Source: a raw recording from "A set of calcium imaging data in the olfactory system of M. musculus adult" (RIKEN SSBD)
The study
The authors use in vivo two-photon GCaMP imaging of sensory neurons, their axon terminals in glomeruli, and mitral/tufted (M/T) cells to compare activity during nasal airflow and during odors at several dilutions.

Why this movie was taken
It is one trial of a concentration series (butyric acid and 'Hex' at several dilutions, plus blanks), here butyric acid 1:8100. The mouse is tracheotomized, with artificial sniffing at one cycle per 0.6 s (inferred). GCaMP3, brighter when calcium rises, is in M/T cells (dendrites in glomeruli, inferred). Both panels show the same 509 x 24 µm strip, 0.66 µm per pixel. Top: fluorescence in gray, lightly smoothed. Bottom: dF/F against the mean of 48-53 s, 4 µm blur: black no change, red +30%, yellow +80%, white +150% or more, blue -25%, cyan -50%. 207 frames, 0.106 s apart, each the mean of 3 scans, cover 48.0-69.8 s of a 73 s recording. Stimulus times were not recorded; onset near 55 s is inferred from sampled trials of the series, and offset is unknown. There is no breathing trace and no motion or bleaching correction; the strip shows little depth or surrounding tissue.

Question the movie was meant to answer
Does calcium in this strip change around the presumed odor period at this dilution, where, in which direction, and is any change tied to the sniff cycle?

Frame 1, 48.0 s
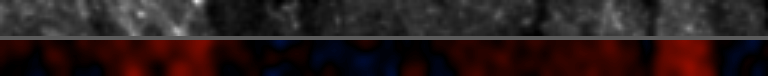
The strip crosses the olfactory bulb's input layer, where mitral and tufted cells probably send their apical dendrites into glomeruli. In the mouse, each glomerulus collects axons from sensory neurons expressing one odorant receptor; their glutamate excites the dendritic tufts, while periglomerular and short-axon cells restrain or reshape that drive. Calcium entering the tufts during depolarization and spiking brightens GCaMP3, which lags and smooths the electrical events. Other work shows that nasal airflow alone drives sensory neurons, at least partly through mechanosensation (PMC7378796), so artificial sniffing alone can pace the bulb. The trial asks what a dilute butyric acid stimulus adds to, or takes from, that background.

The network is already active here, about 7 s before the presumed odor. Calcium stands only about 15% above the reference mean in a sharply bounded territory about 35 µm wide near one end of the strip, and about 10% among the bright, branching processes toward the other end; between them it is within a few percent of the mean. Such patchiness suggests separate glomerular units, some caught near a peak, perhaps of a sniff-driven cycle. Since 48-53 s defines the reference, this is fluctuation around ongoing activity rather than a rise from silence, and one frame cannot show whether it follows the sniff.

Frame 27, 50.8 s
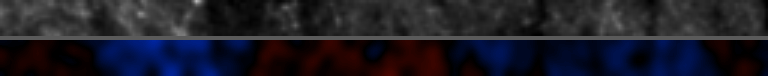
The mitral and tufted dendrites are being driven once per artificial sniff before any presumed odor. In the branching processes calcium peaks at 48.6, 49.2, 49.8 and 50.4 s and sinks in between, as it does now, a strict 0.6 s cycle of about 5-14% either side of the mean. Sniff-paced sensory input is the likely driver, since airflow through the nose excites sensory neurons even without odor. The tissue and tufts toward the opposite end follow the same cycle at a similar size, slightly later than the branches. The narrow territory that stood out at 48.0 s then peaks at only about 7-9%, so that first peak was unusually high.

The middle of the strip hardly takes part, moving only 1-4%, so the same airflow drives neighbouring glomeruli very unequally; movement of the whole tissue would not spare it so consistently. Where it does cycle, together with the tissue bordering it on the branches' side, it rises about 0.1 s before the branches. That explains why it is slightly raised now while its neighbours are still low: the sign differs because the timing differs, not because one territory is inhibited whenever another is excited.

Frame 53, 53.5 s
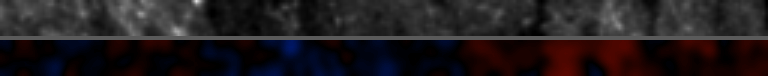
The network keeps answering every sniff, still before the presumed odor, with each glomerular group at its own fixed delay. Calcium in the branching processes peaks near 51.0, 51.6, 52.2, 52.8 and 53.4 s, about 6-8% above the mean, and falls about as far or slightly further below between sniffs. The tissue and tufts toward the opposite end peak roughly 0.1 s later each time, which is why they are raised about 7% now, at 53.5 s, when the branches have already returned to the mean. Near 52.6 and 53.1 s both groups are between sniffs and low together.

An unbroken series of 0.6 s cycles leaves little room for a slower 2 s rhythm. A lag that stays constant probably reflects receptor-specific input latency or local inhibition; a single global brightness change or uniform movement would not produce it easily.

The middle of the strip stays within about 3% of the mean throughout. No lasting shift in baseline has appeared.

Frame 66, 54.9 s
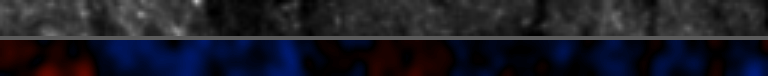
The branching processes and the glomerular tufts farthest from them are both still paced by the artificial sniff as the presumed odor onset approaches. Calcium in the branches peaks at 53.9 and 54.6 s, about 6-9% above the mean, and is low near 53.7, 54.3 and again now. The far tissue and tufts peak at 53.5, 54.0 and 54.7 s, about 5-10% up, and are about 4% below the mean now. The branches reach each peak slightly before the far tufts, so a single moment can find one group falling while the other is still high, although both obey the same rhythm.

The swings repeat at the same sniff phase in every cycle, while the middle of the strip stays almost flat. Random noise would not repeat in this way, and a depth shift shared by the whole tissue should also show in the middle, so airflow-driven sensory input remains the better explanation.

No group holds a lasting change. The tufts beyond the branches, which tend to turn upward slightly ahead of them, are just above the mean, within the ongoing fluctuation.

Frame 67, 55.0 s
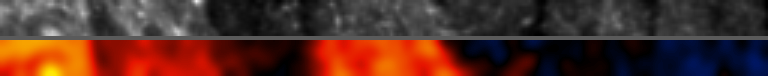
Mitral and tufted dendrites in several glomerular territories are suddenly and strongly excited, the first event clearly larger than the sniff-paced fluctuation. Within one 0.1 s frame, calcium reaches about 50% above the mean in the tufts beyond the branches, with one spot near 80%, about 20-25% in the branching processes, and about 40% in a separate territory 75-90 µm wide in the middle. The middle territory had barely followed the sniff until now. Sharp borders enclose these rises, while the gap between the branches and the middle territory barely changes and the far tufts stay near or slightly below the mean. The same structures brighten in place, which argues against movement.

The rise starts straight after a trough of the branches' cycle, about when their next upswing was due, so it suits the first odor-bearing sniff: sensory axons probably released glutamate nearly synchronously onto tufts of several receptor identities, with different strengths. A pressure change from valve switching could also drive airflow-sensitive inputs, and one frame cannot separate the two.

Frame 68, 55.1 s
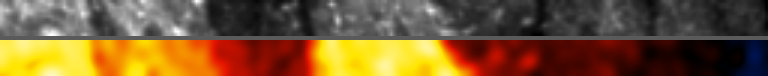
The excited glomerular territories keep building calcium while their borders stay put, so the response grows within fixed units and does not spread from one to the next. In 0.1 s, calcium climbs to about 90-110% above the mean in both the tufts beyond the branches and the 90 µm middle territory, and to about 50-60% in the branching processes. Two consecutive rising frames on the same structures make noise or a brief shift unlikely. Glutamate release probably continues through this sniff, and GCaMP3's own lag would also stretch the rise.

The gap, nearly flat a frame ago, is now about 20-30% up, and tissue beyond the middle territory moves from slightly below the mean to roughly 10-20% above. That could be weaker or later synaptic drive, but out-of-focus light from active neighbours could contribute. The far tufts stay near the mean, so strong drive remains selective. Whether it repeats with each sniff will help separate odor from a valve transient.

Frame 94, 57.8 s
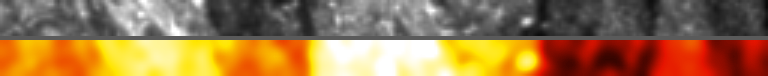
Excitation has become a sustained response, recruited in stages and repeated with each sniff. The tufts beyond the branches and the middle territory are half-risen by 55.1 s, the branching processes by 55.2 s, the adjoining processes and a round body about 10 µm wide, possibly a tufted cell soma, by 55.4 s, the narrow 40 µm territory by 55.6 s, and the outermost tufts only near 56.5 s. Receptor affinity or local inhibition could set these delays. Calcium in the middle territory reaches about 150% above the mean by 55.6 s and crests near 170% with each sniff.

A blank trial of this series separates most of this from valve or carrier flow: there the middle and narrow territories and the tufts beyond the branches change by about 5% on average, and the branches rise 20-30%. Most of the excitation is therefore probably odor-driven glutamate release, but part of the branches' response need not be. The far tissue, which falls about 10% in the blank, is raised 15-25% here for the first two seconds.

Calcium in the tufts beyond the branches swings by about 20% either side with every sniff, so the drop to 55-60% now is a trough riding on slow decline. The branches instead peak near 125% at 56.3 s and then fade smoothly, having lost almost all of their sniff modulation. The gap reaches 80-95%, peaking late, near 57 s; out-of-focus light remains possible.

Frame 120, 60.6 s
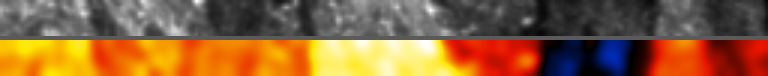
The response is splitting: most glomerular tufts follow each sniff while declining at different rates, one group fades without the rhythm, and one territory slips below baseline. Calcium in the tufts beyond the branches peaks every 0.6 s, at about 95% near 58.1 and 58.7 s and still about 80% at 60.5 s, with troughs of 45-60% between. The narrow far territory cycles between about 20 and 50% and peaks roughly 0.1 s later, which explains why it is still low at 59.2 s.

Calcium in the branching processes fades smoothly from about 100% to 55%, with hardly any sniff modulation until a small cycle returns near 60 s. The adjoining processes fall steadily from about 100% at 58.1 s to 35%, the round body with them, while the middle territory declines only to roughly 115-130%. The outermost tufts, slowest to respond, crest near 20%. Receptor adaptation or growing inhibition, at different rates per glomerulus, could explain this.

The far tissue sinks from about +14% to roughly -5%, reaching -10% at its core. In the blank trial it is already 10-15% low over the same seconds, so the flow change alone may suppress it, with the odor response masking this at first.

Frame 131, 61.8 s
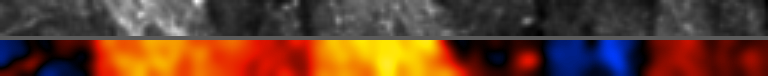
Several glomerular tufts lose their excitation together, probably because odor-driven glutamate release onto them has ended. Calcium in the tufts beyond the branching processes dips to about 40% above the mean at 60.8 s and rebounds to about 60% at 61.0 s, one more ordinary sniff cycle. It then falls through 61.3 s to the mean now, with no recovery at the next expected peak. The adjoining processes come down to about 5% over the same second, the narrow far territory from about 40 to 20%, and the middle territory from 115 to about 70-85%. In the blank trial, the far tissue rebounds abruptly at about 61.2 s, which suggests that the stimulus valve closes near then, about 6 s after onset; odor offset therefore explains the missing beat better than slow adaptation.

The branching processes hold out. Their calcium stays near 40-60%, and their sniff cycle, almost flat during the odor, grows again. Since the cycle returns at nearly the same average calcium, a saturated indicator cannot explain why it was missing. Lingering odor at higher-affinity receptors or sustained mitral/tufted firing could keep them active.

The far tissue deepens to about 12-15% below the mean, whereas in the blank it rises above the mean at this time, so this later suppression probably follows the odor.

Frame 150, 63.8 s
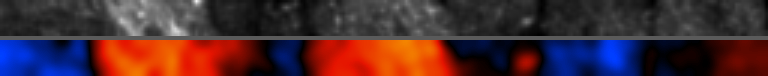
The tufts beyond the branching processes pass from losing excitation to being held below their resting, airflow-driven level. Calcium there is about 10% under the mean by 62.1 s and 15% by 62.6 s, and stays there with only a faint sniff ripple. Other territories still cycle, so airflow has not simply stopped. Odor-excited mitral/tufted glomeruli also become suppressed after offset in other work (PMC13066794), and suppressed mitral/tufted calcium usually comes with reduced glutamate input (PMC8059884), so adapted or presynaptically inhibited sensory terminals are plausible. The blank keeps its baseline to the end, so bleaching does not explain the fall.

The branching processes, middle territory and round body cycle together, high at 62.8 and 63.4 s, low at 63.1 and 63.8 s. The branches swing between about 40 and 70%, the middle between 40 and 75%, so residual odor input or prolonged mitral/tufted excitability probably rides on sniff drive. The branches now peak about 0.15-0.2 s earlier in the sniff than before the odor, whereas in the blank their timing never moves. Other work reports such a phase advance in odor-excited mitral cells (PMC7378796). The narrow far territory keeps its original timing, so it now peaks about 0.2 s after the branches and seems to oppose them.

The gap's edge beside the middle territory drops to about 10% by 62.1 s and to the mean by 63 s, while its half beside the branches fades slowly from 28 to 16%.

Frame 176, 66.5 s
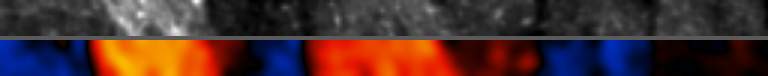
The remaining excitation is sniff-locked drive riding on a residual elevation, which persists in the branching processes and fades in the middle territory. In the branches calcium rises and falls with every sniff, from troughs of about 32-40% to peaks of 65-70% above the mean, with no loss of peak height between 63.8 and 66.5 s. In the middle territory the peaks slip from about 65% to 45% and the troughs from 38% to 25%. At matched phases 1.8 s apart (64.7 and 66.5 s), the branches hold near 55% while the middle falls from 50% to 37%. Slow odor clearance at sensitive receptors, or persistent mitral/tufted firing, could keep the branches active longer. The round body fades from about 30% to 15-18% at its peaks.

The tufts beyond the branches stay about 10-18% below the mean. The far tissue swings with the sniff between about 5 and 15% below, averaging 10-12%, so sniff input probably still modulates it without restoring its baseline. The gap's edge beside the middle territory joins them, settling about 10% below the mean. The narrow far territory sinks to about -14% at 65.7 s and then recovers, still peaking about 0.2 s after the branches. Lasting inhibition or adapted sensory terminals remain plausible.

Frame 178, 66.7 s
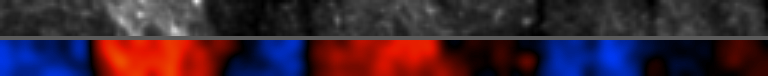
The tufts that are still excited are entering another trough, probably the quiet phase between airflow-driven bursts of sensory glutamate release. In 0.2 s calcium drops from about 55% to 32% above the mean in the branching processes, and from 37% to about 20% in the middle territory. The branches reach the same depth as in the preceding troughs, so this is cycling rather than final shutdown.

The middle territory is not uniform: both halves lose about 16%, but the half beside the gap ends lower, near 17%, than the half toward the adjoining processes, near 26%. It may hold two glomeruli, or dendrites with unequal residual drive.

The gap's edge beside the middle territory is now about 15% below the mean, and the far tissue and the tufts beyond the branches dip slightly further, to about -15%. The outermost tufts rise weakly instead, which argues against uniform dimming. Structures keep their lateral positions, and although a small depth shift cannot be excluded, it would have to recur with every sniff.

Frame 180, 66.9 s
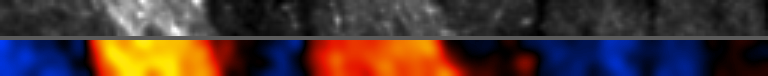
The branching processes and middle territory have come out of the trough, probably because the next sniff has driven another synchronous burst of sensory glutamate release. Calcium climbs in two steps within 0.2 s, from about 32% to 70% above the mean in the branches and from about 21% to 42% in the middle territory. This supports cycling rather than final shutdown. Three sniff cycles earlier, the branches peaked at a similar level but the middle territory stood higher, near 54%, so its residual drive is still fading faster.

Both halves of the middle territory rise together, the half beside the gap staying about 14% lower, so they probably share the sniff input and differ mainly in how much residual drive they keep.

The tufts beyond the branches and the far tissue stay below the mean, only slightly less so. The narrow far territory slips to about 10% below as the branches rise, in keeping with the later sniff timing it has shown since the odor. These opposing changes argue against uniform brightening, though a small depth shift could still contribute.

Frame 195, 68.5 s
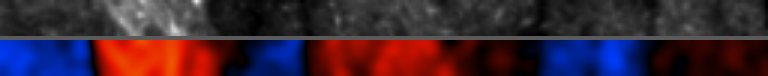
The sniff still paces a persistent after-response, since calcium in the branching processes and middle territory swings together every 0.6 s. Highs fall near 67.0, 67.6 and 68.2 s, lows near 67.3, 67.9 and now. Airflow-driven glutamate release probably rides on residual odor input or prolonged mitral/tufted excitability. The branches still reach about 70% above the mean at each high and are near 34% now, much as three cycles earlier, so their elevation is not measurably fading. The middle's highs slip only from about 42 to 39% and it is near 19% now, a slower decline than before. The round body drops close to the mean at the lows.

The far tissue stays suppressed but is also modulated: about 8-10% below the mean near the others' highs and 15% below at their lows. Sniff input probably still reaches it under lasting inhibition or weakened drive, though a small depth shift could add to such shared swings. The narrow far territory peaks near 67.2, 67.8 and 68.3 s and is lowest as the branches rise or peak, so it follows them at a fixed delay of about 0.2 s in each cycle rather than opposing them at some and not at others. The tufts beyond the branches remain about 11-17% low.

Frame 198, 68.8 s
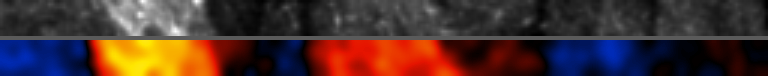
The branching processes and middle territory are excited again, probably by the next airflow-driven burst of sensory glutamate release. Calcium climbs over about 0.2 s, from 34% to 70% above the mean in the branches and from about 19% to 33% in the middle territory, then levels off by 68.8 s. Three sniff cycles earlier, at 67.0 s, the branches peaked just as high but the middle reached about 42%. The after-response in the branches is therefore not fading at its peaks, while the middle is still declining slowly.

The gap beside the middle territory recovers toward the mean, and the tufts beyond the branches and the far tissue become less suppressed without reaching baseline, so weak sniff drive probably still reaches them.

The narrow far territory instead slips from slightly above the mean to about 7% below it as the branches rise, as it did at 67.0 s, and is already turning upward now. That is the delay of about 0.2 s seen in each recent cycle. The change is small in one cycle, but its repetition argues against noise and against uniform brightening.

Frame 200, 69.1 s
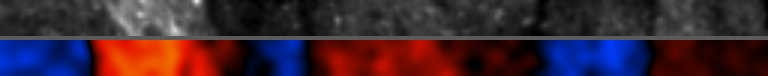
The branching processes and middle territory are sliding into the next trough, probably as the airflow-driven burst of sensory glutamate release ends. Over about 0.3 s, calcium falls from 70% to about 38% above the mean in the branches and from 33% to roughly 17% in the middle territory. This decline follows the lows near 67.9 and 68.5 s at close to the 0.6 s sniff interval, so the after-response still cycles above a residual elevation rather than shutting off.

The gap's edge, the tufts beyond the branches and the far tissue sink again, the far tissue to about 16% below the mean, consistent with weak sniff drive under lasting suppression.

The narrow far territory does the reverse, rising from about 7% below the mean to about 11% above by 69.0 s, while the outermost tufts change less. This again matches its later sniff timing, probably through longer input latency or local inhibition, although uneven depth movement remains possible.

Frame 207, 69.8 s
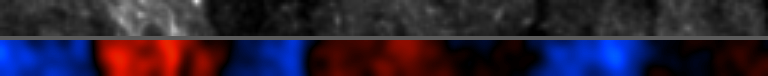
The branching processes and middle territory complete one more cycle that fits the sniff, probably another brief burst of sensory glutamate release. Calcium reaches its low at 69.2 s, peaks at 69.4 s and is low again now: about 33%, 68%, then 21% above the mean in the branches, and 13%, 29-34%, then 9% in the middle, whose two halves peak unequally. The branches' peak matches 68.8 s, 0.6 s earlier, while the middle's is slightly lower. The rise takes about 0.2 s and the fall about 0.4 s, as expected for a brief burst followed by calcium clearance and slow indicator decay. The present trough is the branches' deepest since the odor response, but one cycle cannot show that the after-response is ending.

The narrow far territory dips slightly below the mean at the branches' peak and is highest near 69.6 s, about 0.2 s after it, then falls back to the mean; its timing has stayed put while the branches' moved, so the two are displaced in phase rather than mirror images. The tufts beyond the branches and the far tissue remain roughly 10-20% low and sink again now, so suppression, like the residual excitation, outlasts the movie.

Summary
Mitral and tufted cells receive sensory glutamate in glomeruli, while local interneurons can restrain it. From 48.0 to 54.9 s, calcium in the branches, far tissue and tufts beyond the branches cycled by 5-10% with every 0.6 s sniff, each at its own fixed delay; the middle territory hardly took part. At 55.0 s, the tufts beyond the branches, the branches and the middle territory were excited together within sharp borders. By 55.6 s the middle territory reached 150% above the mean and the adjoining processes had joined; the branches peaked near 125% at 56.3 s and then faded smoothly, almost without sniff modulation, while other territories cycled strongly. The narrow far territory repeatedly reached about 50%. The far tissue rose about 20%, then sank below the mean after 60 s. Between 61.1 and 61.8 s, the tufts beyond the branches and the adjoining processes lost their excitation; those tufts then stayed about 15% below the mean. The branches regained their rhythm and kept cycling between about 35 and 70% with no loss of peak height, peaking about 0.15-0.2 s earlier in the sniff than before; the middle slowly faded. At 69.8 s, a trough, about 20% remained in the branches and 10% in the middle. Odor offset, adaptation and inhibition could each contribute to these divergent endings.

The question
Yes, with limits. Calcium rises in several sharply bounded territories at the presumed onset (55.0-55.6 s), and later falls below baseline in the far tissue (after 60 s, deeper from 61 s) and in the tufts beyond the branches (from 61.9 s). Sniff coupling is strong: a 0.6 s period dominates before, during and after the odor in most territories, with delays stable for many cycles, though there is no breathing trace and depth shifts may add to it. Lateral shifts are small, and neighbours cycle at different times and sizes, which argues against uniform movement. In one blank trial of the series, the middle and narrow territories and the tufts beyond the branches change by about 5% on average, so their large responses are probably odor-driven. The branches rise 20-30% in that blank and the far tissue drops 10-15% until about 61.2 s, so valve or carrier flow probably contributes there. The blank returns to baseline, so bleaching does not explain the late suppression. Stimulus times remain unknown.

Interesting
1. The tufts beyond the branches switch from strong excitation to lasting suppression within about a second, while the neighbouring branches stay excited. The same switch occurs with butyric acid at 1:100. Post-odor suppression of odor-excited glomeruli is known (PMC13066794); adapted sensory terminals or presynaptic inhibition could cause it. The switch is clear, its cause uncertain. Imaging sensory terminals and M/T cells together, with GABA-B receptors blocked, would help separate these.

2. The branches carry a cycling after-response for at least 8 s after that switch, shifted earlier in the sniff by about 0.15-0.2 s; in the blank their timing stays fixed. Lingering odor at sensitive receptors or prolonged M/T excitability could support it; a phase advance is known for odor-excited mitral cells (PMC7378796). Persistence and shift are clear, mechanism unknown. Measuring odor clearance at the nose and pausing airflow after odor would test whether it needs sensory input.

3. The narrow far territory keeps its sniff timing throughout, so once the branches advance it peaks about 0.2 s after them and often falls as they rise. A longer input latency or local inhibition could set this timing. Confidence in the delay is good, in its cause low. Faster, motion-corrected imaging aligned to recorded airflow, with sniff rate varied, could separate fixed delay from inhibition.

